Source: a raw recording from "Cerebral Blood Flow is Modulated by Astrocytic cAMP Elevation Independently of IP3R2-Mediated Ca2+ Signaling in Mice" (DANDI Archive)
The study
The authors ask whether raising cAMP in mouse cortical astrocytes changes blood vessel diameter, and whether this needs calcium release through the IP3 receptor IP3R2. Astrocytes express bPAC, a bacterial enzyme that makes cAMP under blue light. Control and IP3R2-knockout mice are comparisons.

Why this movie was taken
It is one of many recordings of bPAC and control mice given a 1 s blue-light pulse; it was not chosen for what it shows. Awake male, 12 weeks, somatosensory cortex from above, one-photon macroscope. The metadata list the Itpr2 mutant strain; whether this animal is a knockout is unsure. Albumin-mScarlet labels plasma, so surface vessels are bright. Left: fluorescence. Right: smoothed change from the first 14 s (grey none, white brighter, black dimmer; ±5%). Two bright walls mean widening, two dark walls narrowing, one of each movement. Blue light: 14.2 to 15.2 s; dimming of all vessels then is light leak. Clip 0 to 89.4 s, 150 frames, each averaging 3 raw frames (5 Hz), about 0.6 s apart; an excerpt of a longer recording. Sideways shifts and broad brightness changes were corrected; slow, even brightening of all vessels can reflect background bleaching. Scale not recorded.

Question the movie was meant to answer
Do surface vessels change diameter after the blue-light pulse, and if so, which, when and in what direction?

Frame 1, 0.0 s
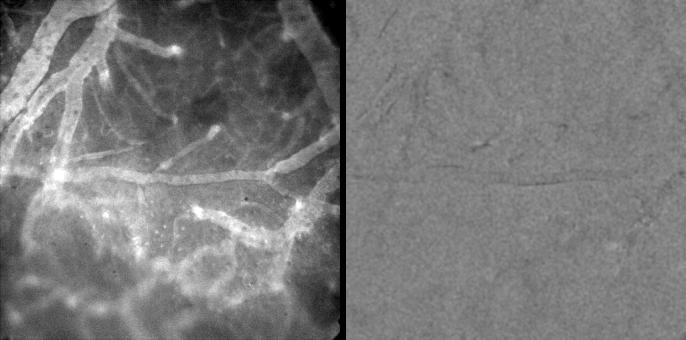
The pial vessel network of an awake mouse's somatosensory cortex is at rest, before any light. Albumin-mScarlet fills the plasma, so each vessel appears as its lumen. Broad trunks gather branches at the edges of the field, a slimmer, even-calibre vessel crosses the middle, and several short branches end in bright spots where they probably turn down into the cortex. The crossing vessel is probably an arteriole and the branching trunks venules. The largest trunk can't yet be called artery or vein, because flow direction isn't visible here.

Arterioles set local flow through the tone of their smooth muscle, which shifts continually with arousal, neural activity and spontaneous vasomotion. Astrocytes, unlabelled here, wrap penetrating vessels with endfeet and form the glia limitans beneath the pial ones. The coming blue pulse should make bPAC raise cAMP inside them, testing whether that signal reaches the muscle and whether IP3R2-dependent calcium release is needed; this animal's genotype is uncertain.

For now, the crossing vessel is slightly narrow, about 5% below its baseline average, with faint dark edges along parts of it, clearer on one wall. The dark-and-bright pair on a short oblique branch fits a small displacement. Such fluctuations are the background any evoked response must exceed.

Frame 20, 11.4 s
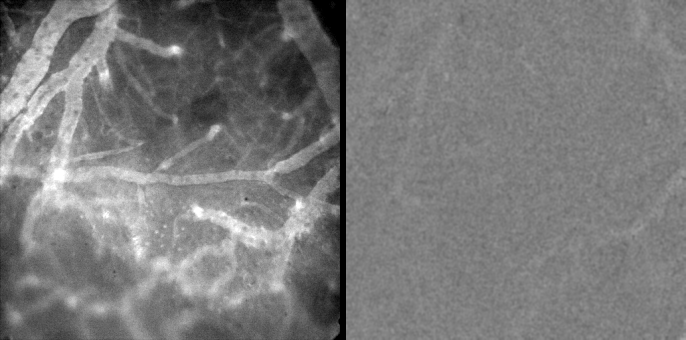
The crossing vessel's calibre wavers spontaneously before any blue light, by about 5% either side of its mean. Both walls darken at 1.8 s, most deeply at 6.6 s (about 7% narrower) and again at 9.0 to 9.6 s, and brighten at 10.2 s as the lumen widens by about 5%; by 11.4 s it is near baseline. The short oblique branch and a thin branch on the opposite side share these swings. Shared changes along a connected tree fit contractile arterioles and strengthen the arteriole reading. Much of the rhythm repeats about every 2.4 s, faster than classical vasomotion near 0.1 Hz, so small movements, breathing-related pressure or arousal could drive it; none is recorded here.

The largest trunk's two walls move slightly in step with this tree, by less than 1% of its width, a first hint that it may be an artery. The broad, blurred vessels on the other side of the crossing vessel behave differently: they tend to brighten, diffusely and without paired walls, when the arteriole narrows, as at 6.0 and 9.0 s. That suggests changing plasma content rather than calibre. A light-evoked response must be larger, longer or better timed than these swings.

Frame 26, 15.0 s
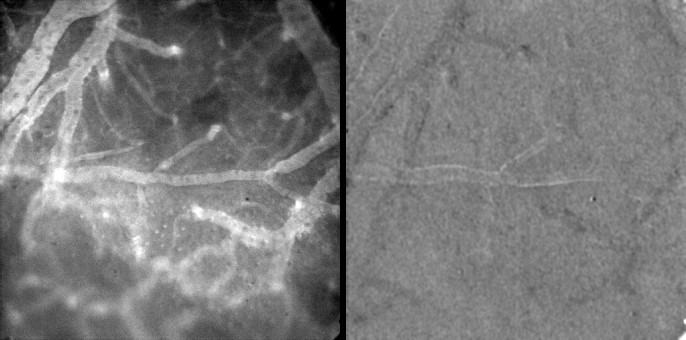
The crossing vessel, the probable arteriole, is starting to widen as the blue pulse ends. Before light its tone only wavered, with faint widening at 12.0 s and slight narrowing at 13.8 s. At 14.4 s, light leak dims all the vessels and any calibre change is hard to read, but the arteriole shows no widening. By 15.0 s both its walls are bright along much of its length, as are those of the short oblique branch, despite that dimming. The broad trunks show no such paired walls; the bright edge on one of them, with darkening beside it, looks more like displacement.

Widening along a connected tree implies relaxing arteriolar muscle. Astrocytic cAMP could be releasing a dilator, but less than a second is early for that pathway. A flash-evoked arousal response, a direct effect of blue light on vascular muscle (reported in other mice without opsins) or another vasomotion swing could also explain it. A single frame cannot separate these, and persistence will be the first test.

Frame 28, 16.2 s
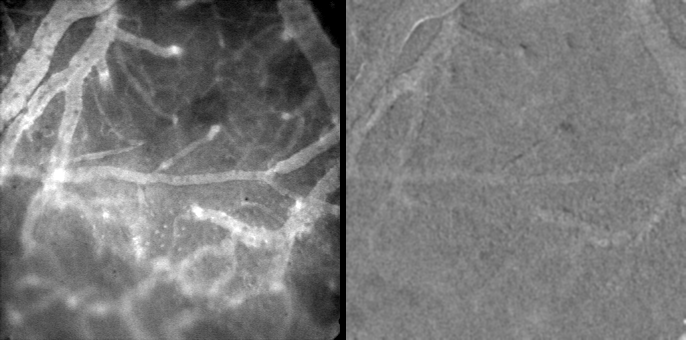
The probable arteriole returns to near its baseline calibre, so the early widening fails its first persistence test. Its walls are still bright at 15.6 s, about 5% wide, but by 16.2 s those paired edges are gone and only a faint, even brightening fills the lumen. The short oblique branch loses its bright walls too and now shows a thin dark line, compatible with slight narrowing or displacement.

Widening that reverses within about a second and barely exceeds the pre-light swings is probably a brief tone fluctuation, perhaps a startle or movement response to the flash; in awake mice, pial arterioles begin dilating about 0.6 s after running starts (PMC7556878). It is weak evidence for astrocytic cAMP, which should outlast a 1 s pulse, but a slower response could still follow.

The branching trunks brighten across their width after the light ends, without paired walls, so this probably reflects signal level rather than venular dilation. The largest trunk differs: its inner wall stays bright while its outer wall shifts slightly the other way, leaving it about 2% wider, several times its pre-light variation. A small, lopsided widening fits this better than simple displacement.

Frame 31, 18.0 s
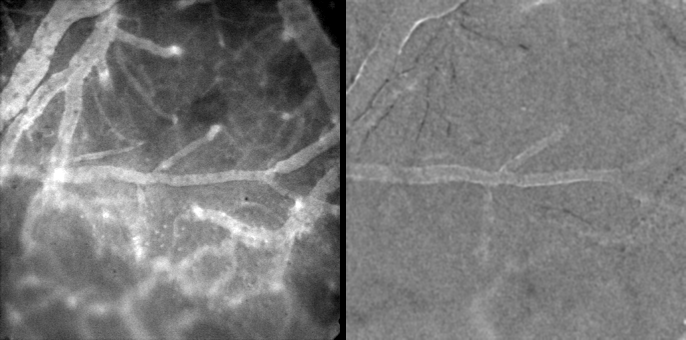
The probable arteriole now widens as a connected tree, about three seconds after the blue light began. It stays near baseline at 16.8 s, but by 17.4 s both its walls are bright, and by 18.0 s the edges are clearer and the lumen is about 8% wider. The short oblique branch and a branch leaving the opposite side brighten with it. The lumen brightens too, as expected if a rounder, deeper plasma column adds signal, whereas the forked trunk doesn't, arguing against a general intensity change.

Relaxation of arteriolar smooth muscle is the likely cause. The delay would suit astrocytic cAMP driving release of a dilator, but a control mouse in this dataset also widens briefly by about 3 to 5% just after the flash, so arousal, neural activity or direct light effects on muscle could explain an episode this small.

The largest trunk widens as well, by about 4% at 18.0 s, with its two walls moving apart and both now bright. The branching trunks, probably venules, show no matching dilation; their dark edges suggest slight narrowing or displacement. Two successive frames already exceed the earlier flickers, though duration remains to be seen.

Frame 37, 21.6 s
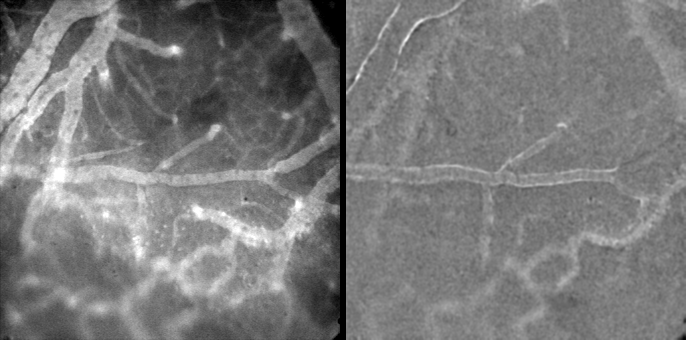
The probable arteriole widens again, after the episode at 18 s failed to last. Its walls fade at 18.6 s and are nearly gone by 19.2 to 19.8 s. From 20.4 s both walls return and become strong and continuous by 21.0 to 21.6 s, when the lumen is about 13% wider. The oblique branch and the branch on the opposite side widen with it, so muscle along the connected tree is probably relaxing together, now about 7 s after light onset and well beyond any swing before light. Astrocytic cAMP could sustain a dilator drive, but the stop-start course also fits vasomotion or arousal.

The largest trunk widens in step, from about 3% at 19.2 s to nearly 8% at 21.6 s, with both walls bright and moving apart. It dipped and recovered with the arteriole at 18 to 20 s and followed its smaller swings before light, so it is probably an artery sharing the relaxation rather than a vein filling passively. The blurred vessels on the other side of the arteriole brighten across their width at 21.0 s, which could be more plasma or a focus change.

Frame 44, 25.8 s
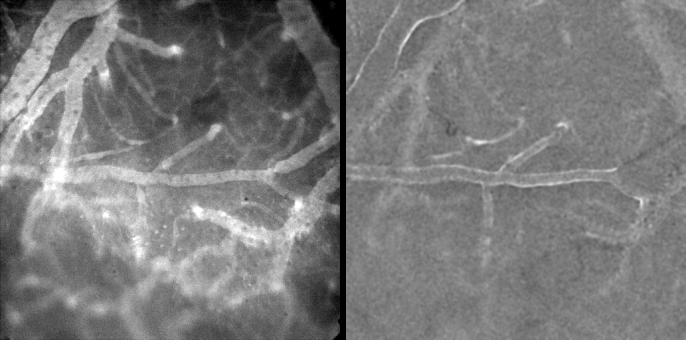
The probable arteriole stays dilated, so its relaxation is now sustained: both walls remain bright through every frame from 21.6 to 25.8 s, and the lumen grows from about 13% to 17% wider after a slight easing near 23.4 s. The oblique branch stays wide and the branch on the opposite side shows clearer edges. More than 10 s after light onset, this outlasts any earlier fluctuation. It fits a lasting dilator drive such as raised astrocytic cAMP, but prolonged arousal or slow vasomotion isn't excluded. The largest trunk keeps both bright walls and stays about 6% wide, as a larger artery sharing the relaxation would.

Small vessels do something different. A thin vessel beside the arteriole brightens at 24.6 to 25.2 s, then the signal shifts into its curved continuation, partly dark beforehand, by 25.8 s. A small side loop stays dark throughout and darkens toward the forked trunk at 25.2 s. This is probably a plasma-rich stretch and red-cell-rich stretches separating and moving along, perhaps after a brief obstruction. A blurred winding vessel brightens and clears within about a second, while the ring-like vessels fade. Such independent timing favours changing plasma content over dilation.

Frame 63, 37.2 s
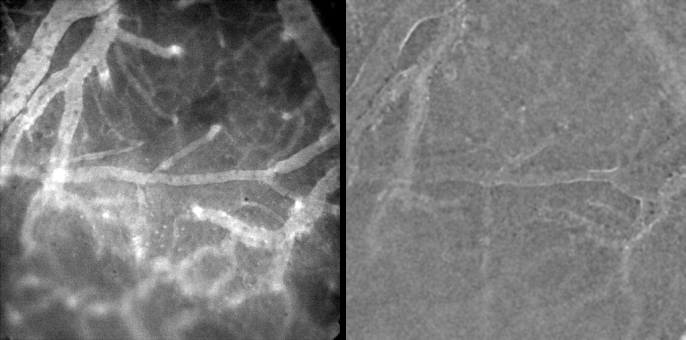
The probable arteriole's dilation swings widely without being lost. About 20% wide at 27.6 s, it falls to 10% at 29.4 s, recovers at 30.6 s, drops to about 3% at 31.8 s, holds near 20% from 33.6 to 36.0 s and is down to about 4% at 37.2 s. The oblique branch and the opposite branch rise and fall with it, so the tree narrows as one. Fine vessels around it stay equally sharp, so these are real changes of lumen.

The troughs come 2 to 6 s apart, faster and less regular than vasomotion near 0.1 Hz. They repeat, at greater amplitude, the same tree's swings before light. Brief constrictor bursts are possible; so are small pressure changes with movement or breathing, acting on arteries whose relaxed walls give more easily. The recovery to 20% suggests the dilator drive, whether astrocytic cAMP or arousal, continues.

The largest trunk follows, from nearly 8% wide at 28.8 s to 4% at 31.8 s, 7% at 33.6 s and 4% at 37.2 s, which strengthens the artery reading.

The thin vessel's bright stretch has gone by 27.6 s, supporting passing plasma rather than dilation.

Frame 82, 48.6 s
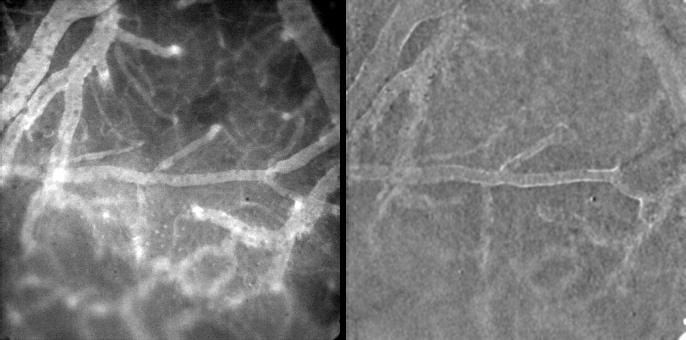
The probable arteriole dilates again, so 37.2 s was a trough rather than the end of the response. It is already about 15% wide at 38.4 s, falls to about 2% at 39.6 s, and then climbs unevenly to about 22% at 45.0 and 47.4 s, much the same peak as at 35 s, before softening to 10 to 13% by 48.0 to 48.6 s. The oblique branch widens out to the tip where it probably dives into the cortex, and the opposite branch brightens across its width, as expected if its blurred lumen carries more plasma. Muscle relaxation therefore probably extends toward the penetrating segments, which astrocyte endfeet wrap.

This peak comes about 30 s after the pulse. In neurons, cAMP-gated currents after a brief bPAC pulse fall with a half-time of about 10 s (PMC8522238), so some cAMP could still be present in astrocytes, but the frames cannot exclude an independent arousal-driven dilation.

The largest trunk follows these swings on a smaller scale, about 3% wide at 39.6 s, nearly 7% at 45.6 s and 4% at 48.6 s. Such matching suits an artery upstream or alongside better than a vein filling late.

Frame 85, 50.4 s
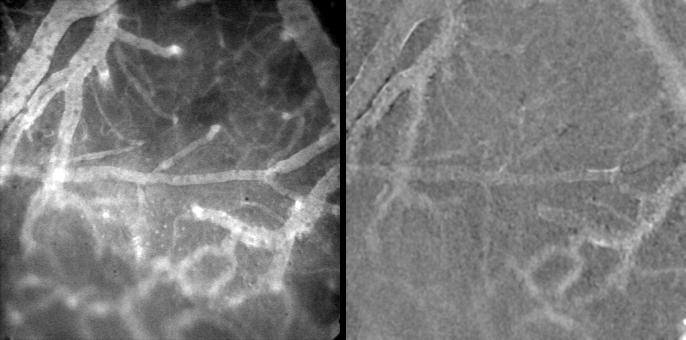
The probable arteriole peaks once more at 49.2 s, about 20% wide, then returns to near baseline calibre within about 1.2 s. Both its walls and those of the oblique branch are at their clearest at 49.2 s, soften by 49.8 s and are nearly gone by 50.4 s, and the opposite branch dims with them. Fine vessels nearby keep their sharpness, so the lumen itself has narrowed along the whole tree.

Narrowing of about 15% per second is quick for arteriolar muscle regaining tone, though not impossible. A brief squeeze from a pressure change as the animal moves or breathes is an alternative. As the arteriole narrows, the ring-like vessels and the probable vein beside them brighten across their width, which would suit blood or plasma shifting between arterial and venous sides in a skull of fixed volume. A persistent dilator drive such as cAMP could raise the peaks without preventing these troughs.

One wall beside the fork stays bright without its partner, so it probably reflects local displacement rather than residual dilation. The largest trunk narrows too, from about 6% wide at 49.2 s to 4% at 50.4 s.

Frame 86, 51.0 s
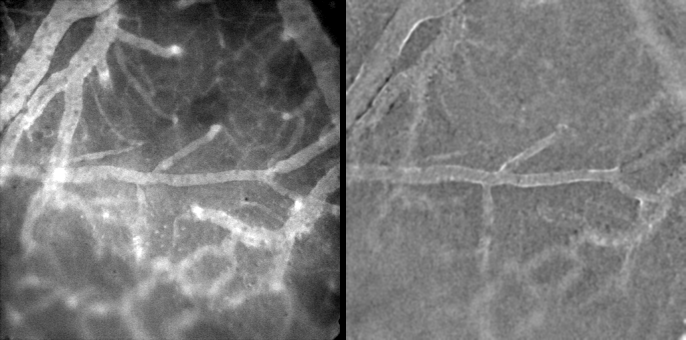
The probable arteriole is wide again only 0.6 s after reaching baseline, by about 12%. Both walls are bright along most of its length by 51.0 s, the oblique branch is edged out to its tip, and the opposite branch brightens across its width.

Arteriolar muscle usually takes a second or more to relax, so closing and reopening this fast may not be muscle alone. It isn't simply a focus shift: blur would soften the walls without narrowing the lumen, and fine vessels nearby stay sharp. The same tree made smaller swings at this speed before the light. A transient rise in pressure around the vessels, from a movement or breath, could squeeze relaxed arteries and let them spring back. The ring-like vessels and the probable vein beside them, bright at 50.4 s, fade as the arteriole reopens, again moving opposite to it.

The dilation that peaked at 45 to 49 s therefore probably continues beneath these interruptions, more than 35 s after the pulse. This fits a lingering dilator drive such as astrocytic cAMP, though arousal accompanying movement could also maintain it. The largest trunk begins to widen again too, mainly at its inner wall.

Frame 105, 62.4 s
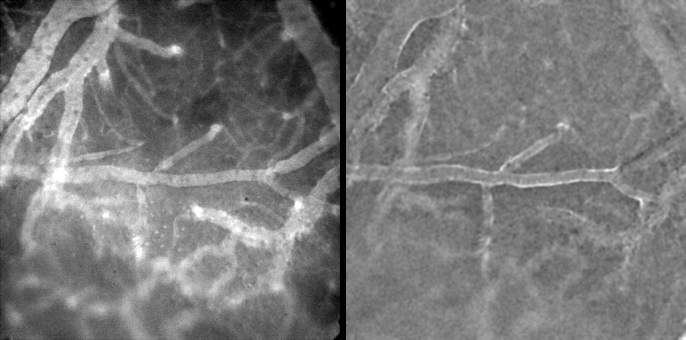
The probable arteriole stays dilated, now about 48 s after the pulse, with no trough like the one at 37.2 s. Both walls are bright throughout, softening slightly at 54.6 s, holding 18 to 21% wide from 55.2 to 58.8 s, dipping briefly to about 11% at 61.2 s and back to 19% by 62.4 s. The oblique branch stays wide to its tip and the opposite branch remains bright, so muscle along the tree is probably still relaxed. This steadier phase suits a lasting dilator drive such as astrocytic cAMP better than vasomotion alone, though prolonged arousal remains possible.

The forked trunk, probably a venule, gradually brightens across its width, with clearer edges on some stretches. Slow passive distension under greater inflow could do this; background bleaching may contribute. The largest trunk keeps its two walls moved apart, but its widening eases from about 7% at 53.4 s to 4 to 5% by 62.4 s while the arteriole holds, so the two are not perfectly matched.

The thin curved vessel brightens steadily this time, suggesting a lasting rise in plasma content or calibre rather than a passing stretch.

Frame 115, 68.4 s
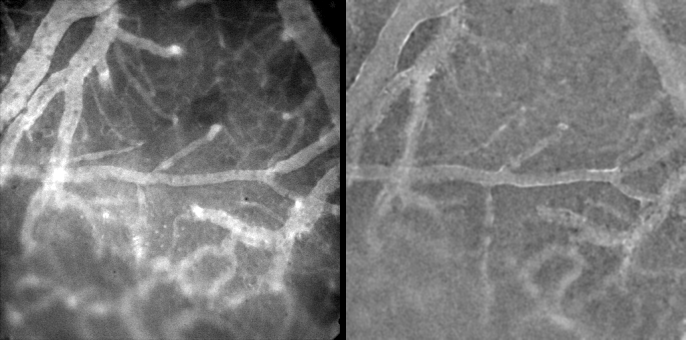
The probable arteriole stays dilated to about 53 s after the pulse, then loses much of its widening. Its walls soften at 63.0 and 64.8 to 65.4 s, and are sharp again by 66.0 to 67.8 s, when it is about 20% wide. By 68.4 s it is down to about 9%, with the walls faint and clearest toward its fork, while the oblique branch loses most of its edging and the opposite branch dims.

The muscle could be regaining tone as cAMP or another dilator drive decays, or this could be another of the tree's brief narrowings. The ring-like vessels and probable veins brighten across their width at the same moment, the opposite-going pattern seen at 50.4 s, and fine vessels stay sharp, so this is more likely a real narrowing with blood redistributing than a focus change. Whether the walls return quickly will help separate a brief swing from recovery.

The thin curved vessel's signal fades near the arteriole by 67.2 s and is stronger in its far continuation at 68.4 s. My "lasting rise" now looks doubtful; another plasma-rich stretch passing is more likely.

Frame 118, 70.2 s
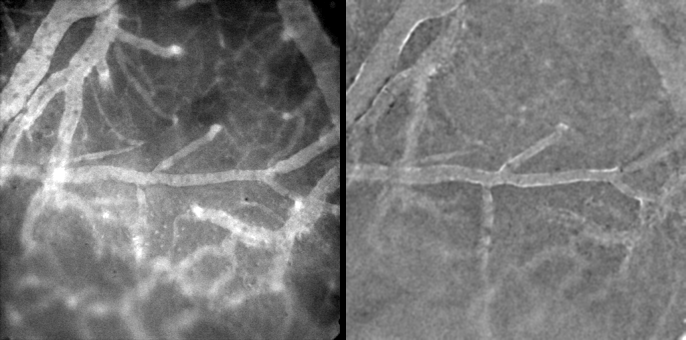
The probable arteriole is clearly wide again about 55 s after the pulse, so the loss at 68.4 s did not end the dilation. It narrows to within about 1% of baseline at 69.0 s, apart from the persistent bright wall beside the fork, begins reopening at 69.6 s, and by 70.2 s is about 12% wide with both walls sharp along most of its length. The oblique branch regains its edges out to the tip, and the opposite branch brightens with it.

The ring-like vessels do the reverse, strongest at 69.0 s and faded by 70.2 s. Because surrounding fine vessels stay sharp, the arterial tree probably did narrow for about two seconds while the veins held more plasma. A brief constriction, or pressure on the vessels during a movement or breath, could do both. The dilator drive, whether cAMP or arousal, probably persists beneath it.

The largest trunk narrows and reopens with the tree, about 7% wide at 67.8 s, 4% at 69.0 s and 6% at 70.2 s. The thin vessel's side loop darkens for a moment at 69.0 s, perhaps red cells packing there briefly.

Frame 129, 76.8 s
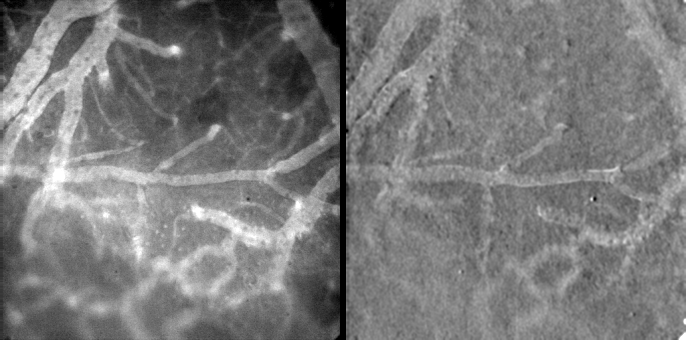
The probable arteriole holds its dilation to about 61 s after the pulse, then loses much of it in the last frame. It is 12 to 17% wide from 70.2 to 72.6 s, eases to 9 to 12% between 73.2 and 75.0 s with the oblique and opposite branches, and returns to about 17% at 75.6 s, so its muscle probably stays relaxed, though less fully than the 20% reached earlier. At 76.8 s the walls are faint except near the fork and the lumen is only about 5% wider, but small specks gain paired dark and bright edges, a sign that the tissue moved. I therefore can't read this as regained tone yet. A slowly decaying dilator drive such as cAMP, or continuing arousal, still fits.

The ring-like vessels are bright at 74.4 s while the arteriole is fairly wide, so their opposite relation isn't strict; their plasma content may also vary independently. The largest trunk's widening shrinks from 6% at 70.2 s to about 3% by 75.6 s while the arteriole remains wide. A larger artery could be regaining tone first, so the two segments are no longer closely matched.

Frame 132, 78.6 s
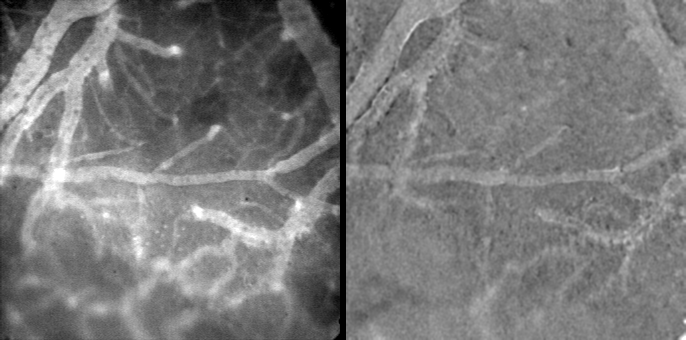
The probable arteriole is still dilated about 63 s after the pulse, so the faint walls at 76.8 s did not mark the end of the response. Both walls are clear again at 77.4 and 78.0 s, but the lumen is only about 9% wider, less than half its best. The oblique branch regains its edges and the opposite branch brightens, so muscle along the tree is probably still partly relaxed.

At 78.6 s all three lose their walls together and the arteriole is within about 1% of baseline, leaving mainly a faint, even brightening of its lumen. The image softens slightly in this frame, so the animal may have moved, but blur alone would not narrow the lumen. The muscle may be regaining tone as cAMP or another drive decays, or the tree may be narrowing briefly as it has before; a single frame can't separate these.

The largest trunk's bright inner wall returns at 78.0 s, and its outer wall is also bright, so it is about 4% wide. Widening explains this pair better than displacement.

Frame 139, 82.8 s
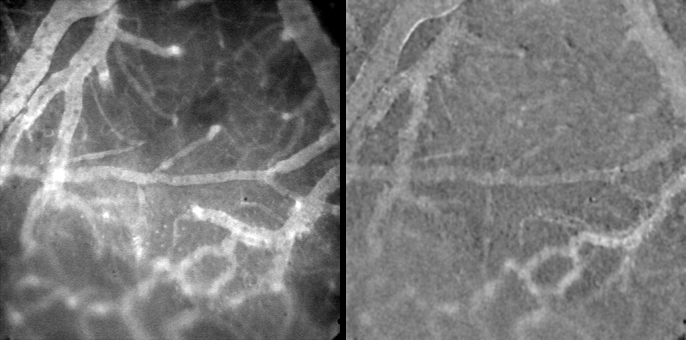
The probable arteriole still dilates in bursts, but its widening is waning. It is about 7% wide at 79.8 s, back at baseline at 80.4 to 81.0 s, 8 to 9% wide at 81.6 to 82.2 s, about 67 s after the pulse, and at baseline again by 82.8 s; the oblique and opposite branches follow each swing. Peaks are now less than half those before 70 s and troughs reach resting calibre, so muscle is probably regaining tone overall as cAMP, arousal or another drive fades. The image blurs at 81.0 s, a sign of movement, and movement could also cause the fast swings by altering pressure around the vessels.

The ring-like vessels and the adjoining probable vein begin brightening at 82.2 s, while the arteriole is still wide, and form one bright connected path by 82.8 s. They brightened little when the arteriole narrowed at 80.4 s, so they don't simply mirror it. A plasma-rich, red-cell-poor stretch filling this path is probable, since nearby blurred vessels brighten less; flow direction isn't resolved.

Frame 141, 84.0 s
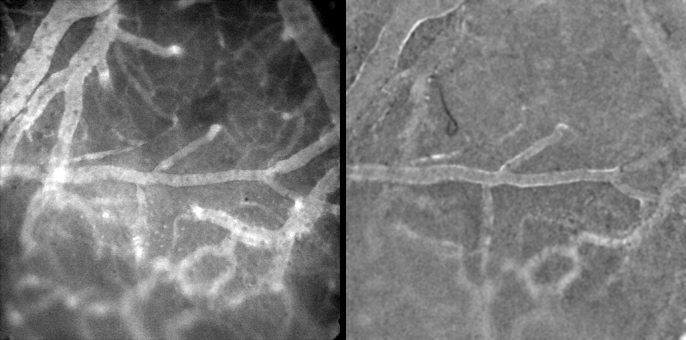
The probable arteriole is wide again about 69 s after the pulse. At 82.8 to 83.4 s its lumen is evenly brighter but no wider than at rest, and by 84.0 s it is about 11% wider with both walls sharp; the oblique branch is edged to its tip and the opposite branch brightens. The ring-like vessels are still bright, though fading, so their signal varies separately from the arteriole's calibre. The muscle probably keeps some relaxation, with lingering cAMP or arousal as possible drives. So fast a reopening resembles the tree's earlier swings and may include release from a brief pressure change as well as muscle.

The thin vessel beside the arteriole brightens at 83.4 s while its curved continuation darkens, first around a small loop and by 84.0 s along a stretch reaching toward the forked trunk. Red cells, which exclude labelled albumin, are probably packing this segment while plasma-rich blood lies next to it. A brief stall could sort blood this way and would match the partly dark continuation near 25 s; local narrowing is also possible. Such switching shows red-cell distribution changing, not necessarily capillary diameter.

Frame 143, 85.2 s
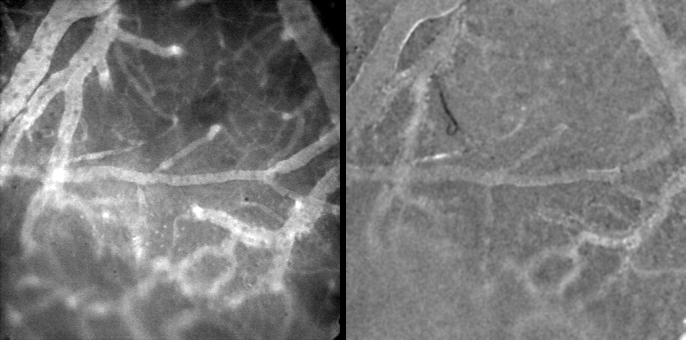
The probable arteriole loses most of its widening about 71 s after light onset. Both walls and the oblique branch's edges soften at 84.6 s. By 85.2 s the lumen is only about 2% wider than at rest and evenly faint, with edges left mainly toward the fork, and the opposite branch dims. Fine vessels stay sharp, so this is probably a true narrowing. The muscle may be regaining tone as cAMP or another drive wanes. Earlier losses like this reversed within a second or two, so this one can't yet count as the end of the response. The ring-like vessels fade rather than brighten this time, so the veins don't always fill when the arteriole narrows. The largest trunk narrows with it, from about 7% wide at 84.6 s to 5%.

The thin vessel's dark looped continuation stays fixed through all three frames, while its neighbouring stretch stays bright, even as the arteriole changes. That persistence favours a red-cell-packed, stalled segment over cells passing through, and suggests a local flow problem rather than one set by arteriolar tone. Local narrowing remains possible.

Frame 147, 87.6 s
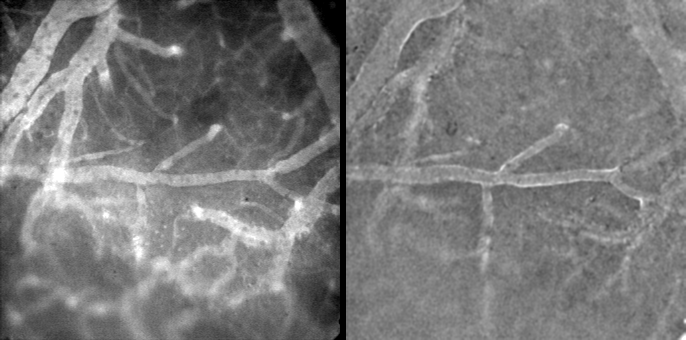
The probable arteriole is dilated again about 73 s after light onset, so the loss at 85.2 s was not a lasting return of tone. It widens from about 6% at 85.8 s to 12% at 87.6 s, joined by the oblique branch to its tip, the opposite branch and a short branch leaving the fork. A climb over about two seconds is slow enough for relaxing muscle. The ring-like vessels fade meanwhile, opposite to the arteriole this time. Lingering cAMP or arousal could still hold this tree partly open, though well short of its earlier 20%.

The thin vessel's looped continuation refills with plasma: it is still dark at 86.4 s, but by 87.0 s only the small loop stays dark, and by 87.6 s the bright stretch beside it has weakened. Clearing within 0.6 s, after about three seconds, favours a brief red-cell plug being released over local narrowing, which would probably reverse more slowly. The widening arteriole might have helped flush it, but one coincidence can't show that.

